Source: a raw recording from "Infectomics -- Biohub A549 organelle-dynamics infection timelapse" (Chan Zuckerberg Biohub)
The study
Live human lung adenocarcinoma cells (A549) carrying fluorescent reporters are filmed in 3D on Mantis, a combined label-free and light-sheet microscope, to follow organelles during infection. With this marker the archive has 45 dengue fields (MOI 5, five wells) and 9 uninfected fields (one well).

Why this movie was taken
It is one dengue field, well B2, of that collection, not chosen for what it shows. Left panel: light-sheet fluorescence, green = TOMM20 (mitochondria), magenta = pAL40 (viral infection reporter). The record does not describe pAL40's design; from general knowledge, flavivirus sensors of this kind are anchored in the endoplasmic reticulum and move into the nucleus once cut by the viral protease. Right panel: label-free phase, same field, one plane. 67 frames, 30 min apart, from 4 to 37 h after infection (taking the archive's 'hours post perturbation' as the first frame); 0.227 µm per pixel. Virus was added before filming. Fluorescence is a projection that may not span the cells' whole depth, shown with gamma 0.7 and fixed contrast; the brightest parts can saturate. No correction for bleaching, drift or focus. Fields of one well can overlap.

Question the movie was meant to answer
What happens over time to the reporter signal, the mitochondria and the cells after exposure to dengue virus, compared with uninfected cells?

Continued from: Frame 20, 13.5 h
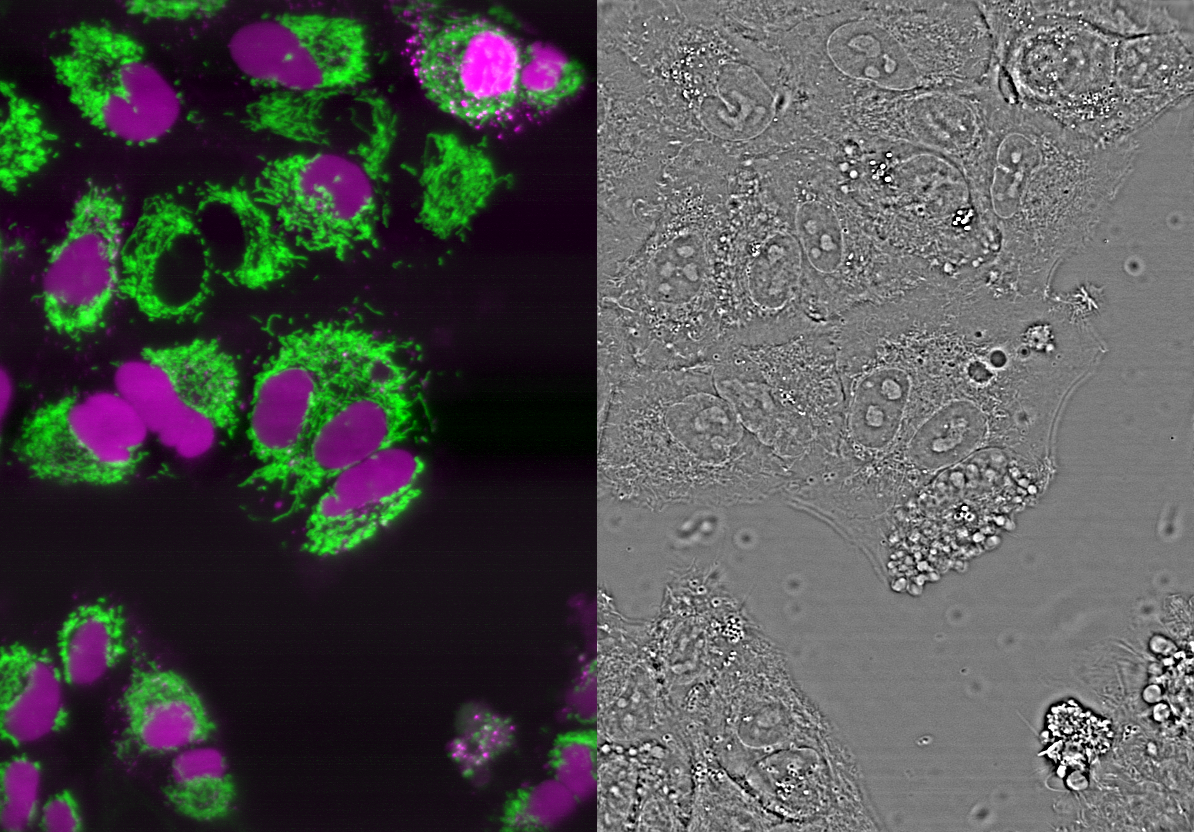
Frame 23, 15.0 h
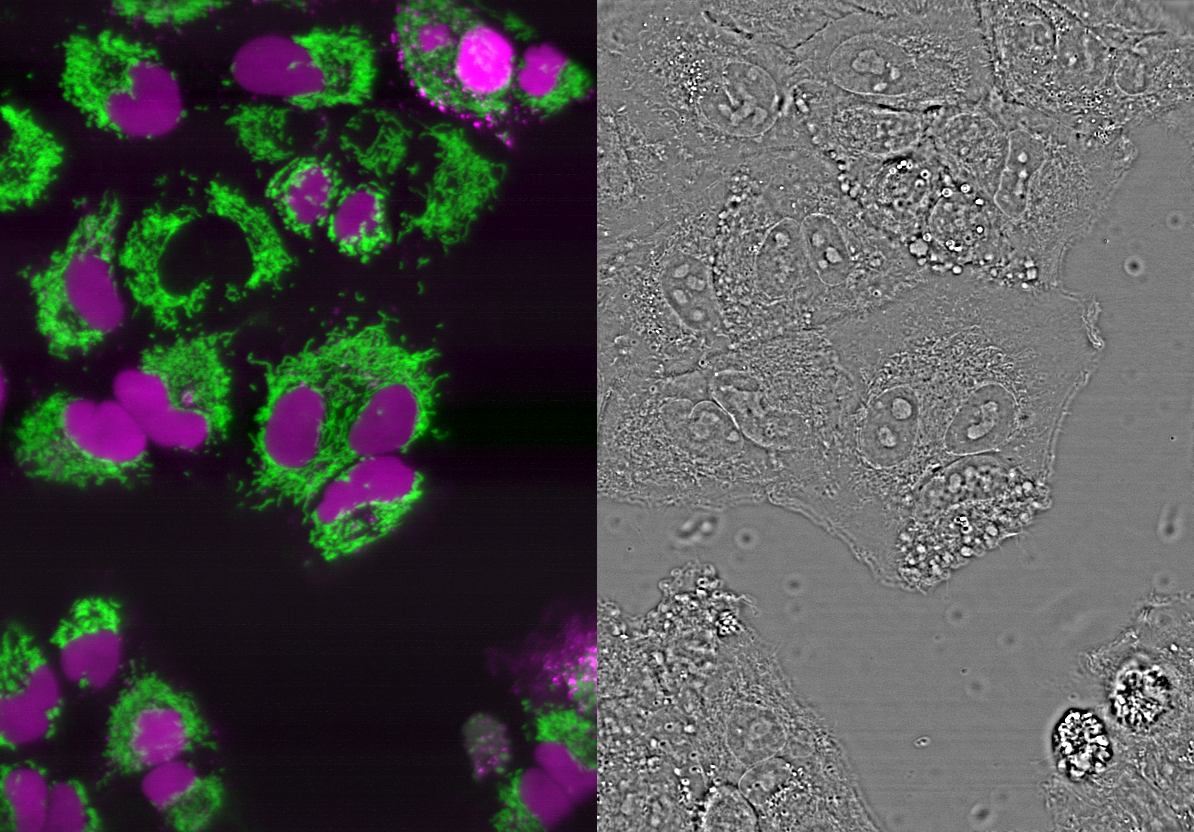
Two neighbouring cells in the upper island divide almost together, one with nuclear pAL40 and one nearly reporter-free. The first is the upper cell that was covered in blebs at 4 h, so that early stress did not stop it from cycling. At 14 h it still has a filled nucleus, but its edges are pulling in and its mitochondria look shorter. By 14.5 h it is two blebbing masses with separate TOMM20 fragments and no filled nucleus; by 15 h pAL40 fills both irregular daughter nuclei. Mitochondrial fission normally accompanies mitosis, so this fragmentation need not be viral. The other cell's daughter nuclei stay dark, as expected with little reporter. pAL40-positive cells therefore still complete division.

In the lower-right group, the cell that retracted at 13.5 h shrinks to a dense clump without separating into daughters or respreading, which now favours death; the first clump also loses most pAL40 puncta.

The two facing TOMM20 crescents clear from between their adjacent dark nuclei, perhaps as the nuclei move together. The binucleate cell's vacuole is gone and its network stays tubular. The lower blebbed cell becomes smoother over its body but keeps blebs along its outer edge, so its recovery is only partial.

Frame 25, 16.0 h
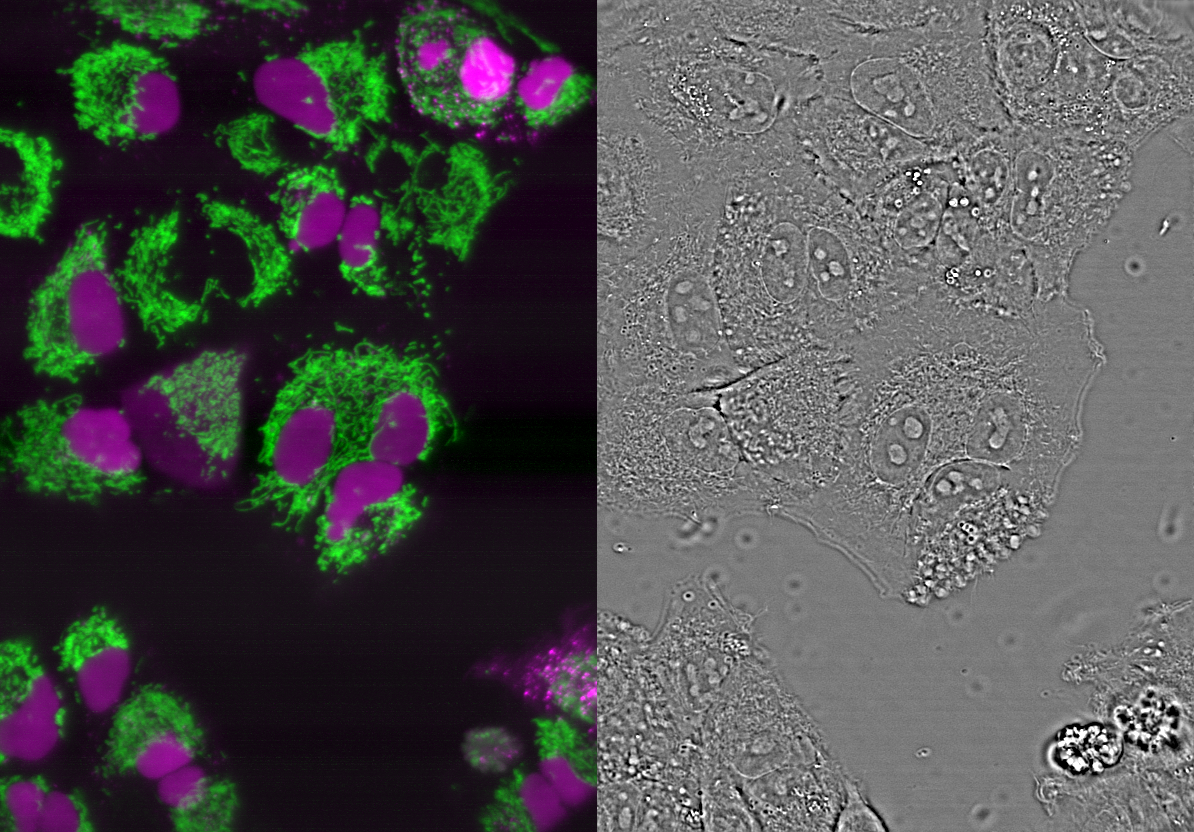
One cell of the neighbouring pair has just released its nuclear pAL40 into the whole cell, probably by entering mitosis. At 15.5 h its lobed nucleus is still filled, though the cell's edge is pulling into a point. By 16 h the nuclear outline is gone, dim reporter fills an angular, contracting cell, and its TOMM20 network is a mass of short pieces. This directly shows the spill previously inferred from vanishing bright nuclei, and supports the freed reporter being soluble. Nuclear rupture in a dying cell is the alternative; the appearance of daughters would settle it. Its partner's nucleus stays filled.

The reporter-positive daughters in the upper island are returning to interphase: their patchy nuclei become smooth and evenly filled, blebs decline, and mitochondria gather to one side. The binucleate cell remains tubular, and both dead clumps persist. The lower blebbed cell still carries blebs or vesicles along its outer edge, so its recovery stays incomplete.

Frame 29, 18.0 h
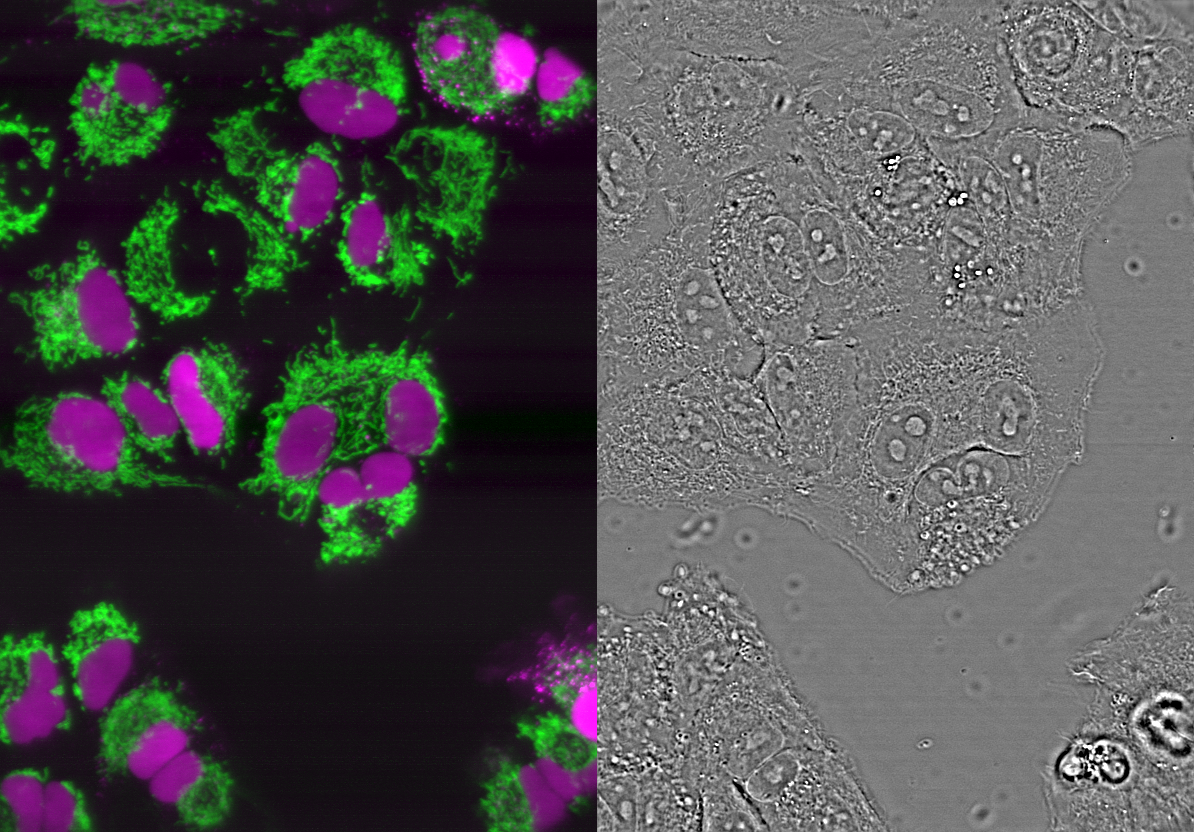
The cell that spilled pAL40 at 16 h was dividing, so nuclear rupture in a dying cell is no longer the best reading. At 16.5 h it has become two rounded bodies with fragmented TOMM20 and no bright nuclei. By 17 h both have reattached and pAL40 fills two nuclei, so the released pool is re-imported within about half an hour once envelopes re-form. The daughters are unequal, one nucleus larger and brighter, probably from uneven partitioning of cytoplasm, though orientation could contribute. Short mitochondria now ring each nucleus.

The lower blebbed cell's nucleus now shows two rounded lobes, with no rounding of the cell and no spill of pAL40, which argues against mitosis. The division between them is not new: from about 4 to 8 h a reporter-lined partition already split this nuclear area in two, before even filling hid it. A long-standing lobed nucleus, or two nuclei pressed together, is therefore likelier than fresh pinching, although the flattening cell and its crowded vesicles may have moved the lobes apart.

The older dead clump loses its last visible TOMM20 and shrinks to two small refractile bodies, as expected of apoptotic remains. The binucleate cell stays tubular with filled nuclei, so reporter relocation still does not predict mitochondrial collapse.

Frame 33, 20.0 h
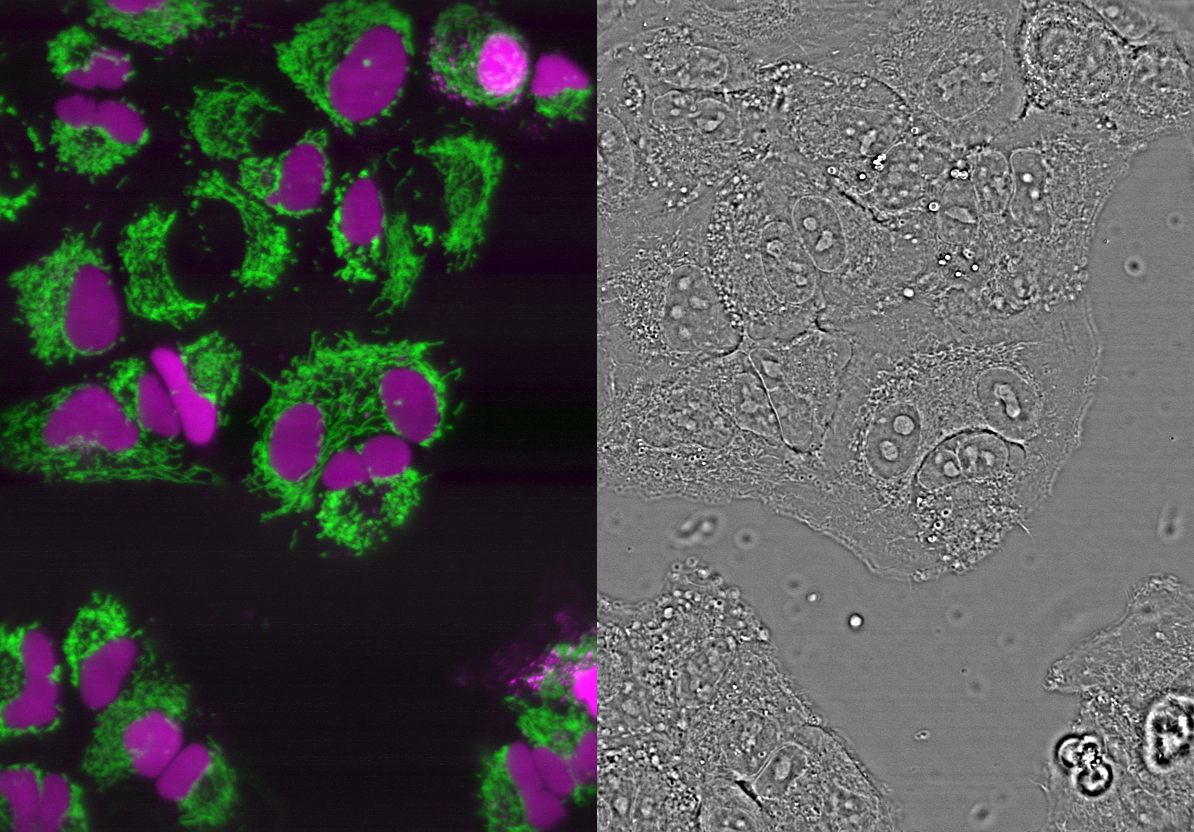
A cell in the upper-left island completes mitosis here, with nuclear pAL40 following the same cycle as in earlier divisions. Its filled, lobed nucleus at 18 h gives way at 18.5 h to dim reporter throughout a rounded cell held by retraction fibres, with its mitochondria in short pieces. Two blebbing masses follow at 19 h, and by 19.5 h pAL40 has refilled both nuclei, so cells with relocated reporter are still cycling at 20 h.

The brighter daughter from the 16–17 h division reshapes its nucleus into a long dumbbell without losing reporter. Its envelope is probably intact and squeezed against its neighbour.

The brightest cell has carried a rounded, ring-bounded inclusion beside its nucleus since about 12.5 h. A small pAL40 body has sat inside the ring since about 14.5 h, and the host nucleus has been pressed flat against it. Between 19.5 and 20 h the pAL40 body disappears while the ring is still present. An engulfed cell or cell fragment losing its reporter would explain this better than a piece of the host nucleus rejoining it, though an overlapping cell is possible. The host nucleus looks mottled; early mitosis or stress could explain that.

The lower blebbed cell sheds or resorbs many vesicles but keeps two nuclear lobes, as expected if the lobes were there before. Mitochondria elsewhere remain tubular.

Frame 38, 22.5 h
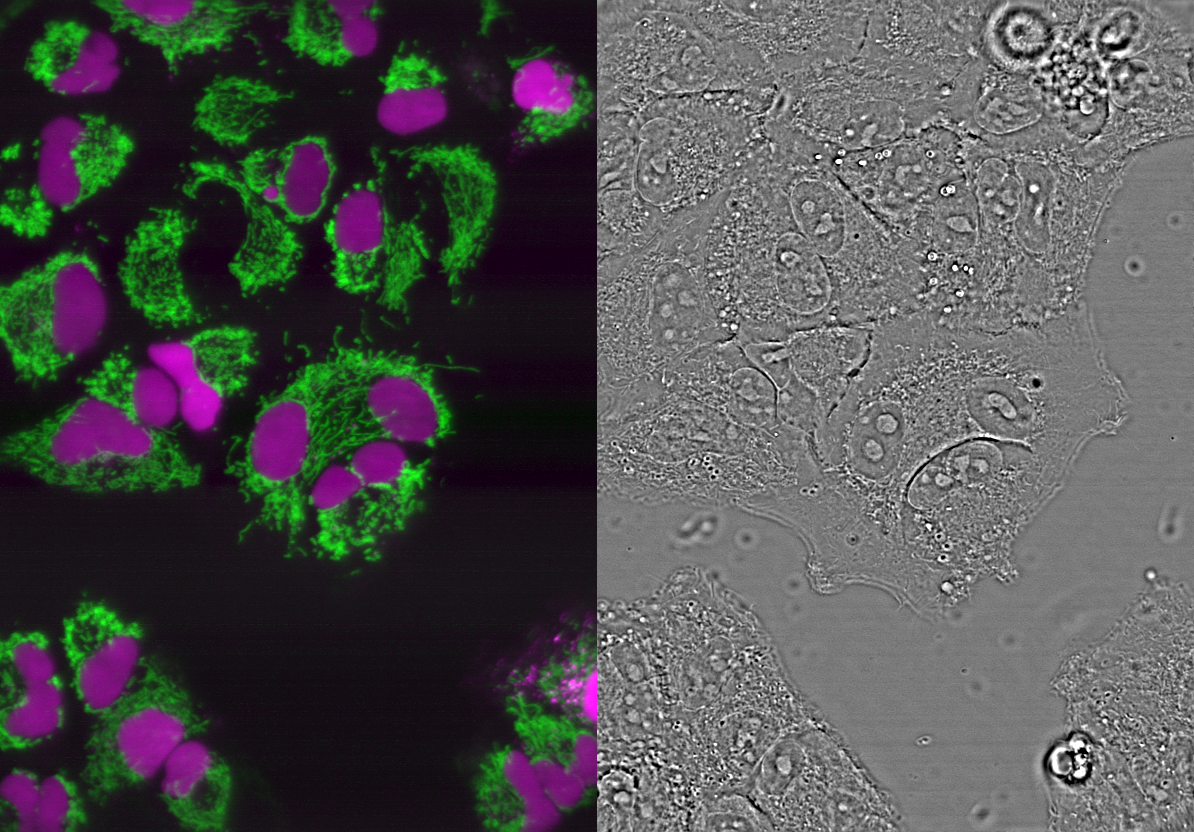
The brightest cell is dying, while its large neighbour completes mitosis. The brightest cell's nucleus stays filled and grows rounder and brighter until 21.5 h. By 22 h the pAL40 body has shrunk, TOMM20 is nearly gone and the cell is a mass of blebs; by 22.5 h only a vesicular clump with barely any reporter remains. This abrupt collapse without daughters suggests apoptosis followed by leakage, though fragments could also have left the imaged depth. The mottling at 20 h was therefore probably stress, not early mitosis. Dengue may have contributed, but so may very high reporter expression.

The neighbour spills pAL40 through an angular cell at 20.5 h and rounds up with short mitochondria at 21 h. By 21.5 h its two daughters have refilled nuclei, and they then separate and spread. The opposite fates of these two cells show that nuclear pAL40 alone does not predict death.

Beside one upper-island nucleus, a small pAL40-filled body persists from 20.5 h, probably a nuclear bleb or micronucleus. The binucleate cell remains tubular.

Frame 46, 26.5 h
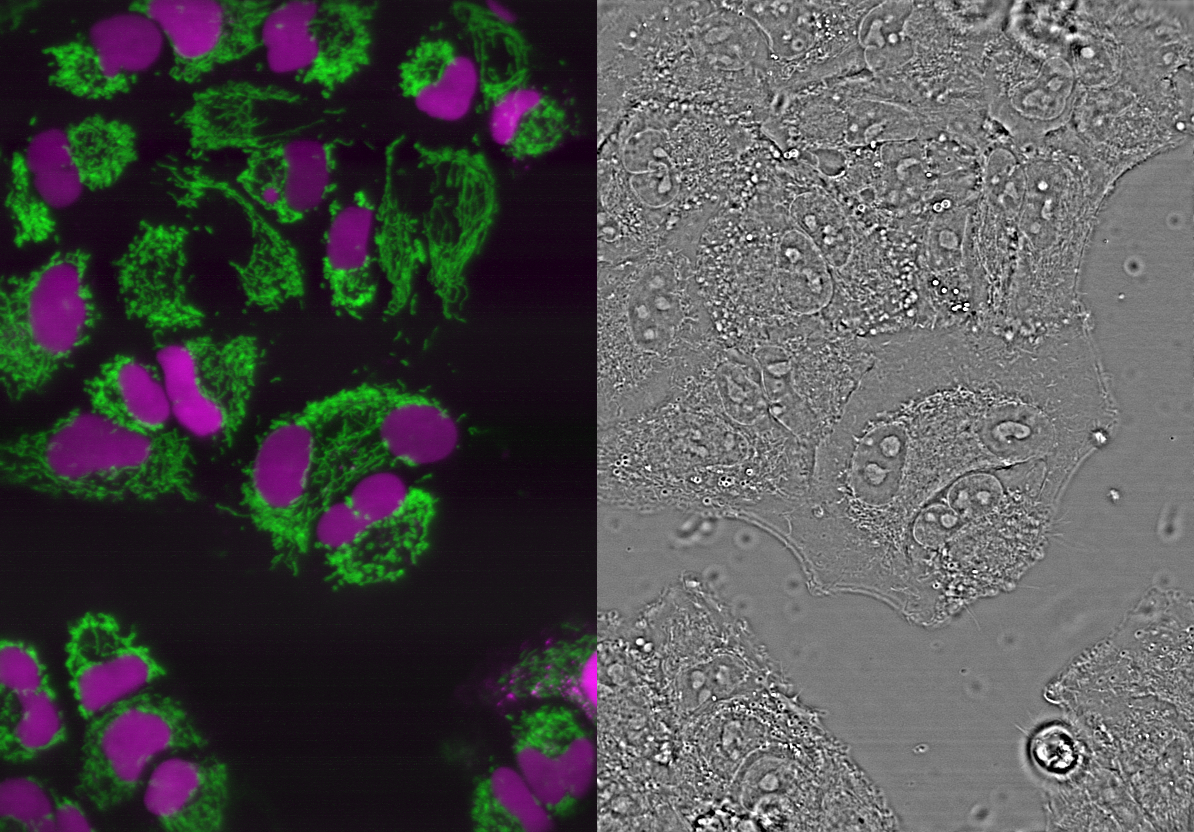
The cells enter a quiet phase here: no division completes, pAL40 stays nuclear, and there is no general mitochondrial collapse. The binucleate cell draws its outlying tubules back toward its two nuclei while its broad lamella stays spread, so it is redistributing its network rather than rounding up. Two reporter-poor neighbours on the island's free side stretch their mitochondria into long, parallel tubules. The reporter-positive cell beside them carries short pieces throughout, but one such pair cannot link that difference to infection.

The dumbbell nucleus gradually loses its waist without leaking pAL40, supporting reversible squeezing. The small pAL40-filled body also persists, so its envelope probably remains sealed.

Beside the dead cell's remains, which round up and shift toward the upper edge of the view, one very bright nucleus becomes smaller, dimmer and patchy by 26.5 h. Its TOMM20 remains, so stress, reporter loss or tilting are all possible. At the lower-left island's edge, a dark, blebby mass appears at 26.5 h; death and mitosis both fit.

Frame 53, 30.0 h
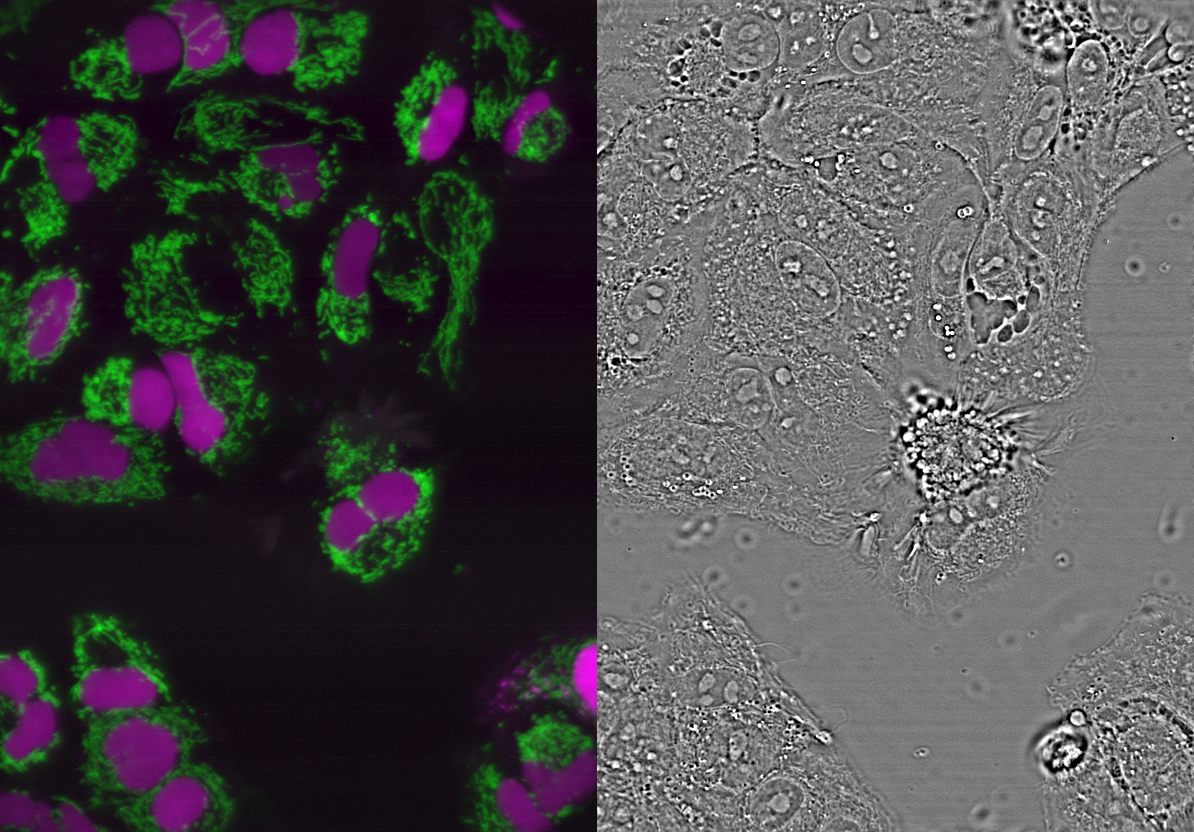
The binucleate cell, stable for most of the movie, vacuolates and then appears to die. Vacuoles surround its nuclei by 27 h and enlarge until 28 h, spreading its mitochondria into a looser mesh. They partly subside by 29 h while both nuclei stay filled. By 29.5 h the cell has contracted, leaving radiating retraction fibres and drawing its nuclei together. By 30 h it is a blebbed clump with sparse TOMM20 and almost no pAL40. Mitosis would also empty nuclei, but so little reporter remaining favours membrane leakage. Its mitochondrial retraction at 26.5 h may therefore have been an early sign of stress.

A reporter-poor neighbour also vacuolates from 27 h; its vacuoles merge and its TOMM20 shrinks to a small patch, without visible lysis. By 29.5–30 h vacuoles appear too in a pAL40-positive cell of the upper-left island and in one of the lower-right group, so several cells enter this state within a few hours. Uninfected cells of this age show no such ring of vacuoles. In Zika infection, vacuoles of this kind come from the ER and precede a paraptosis-like death [PMC6971992]; macropinocytosis is another source, and the ER is not labelled separately here. The adjacent cell with two nuclear lobes keeps its pAL40, so collapse is not yet general.

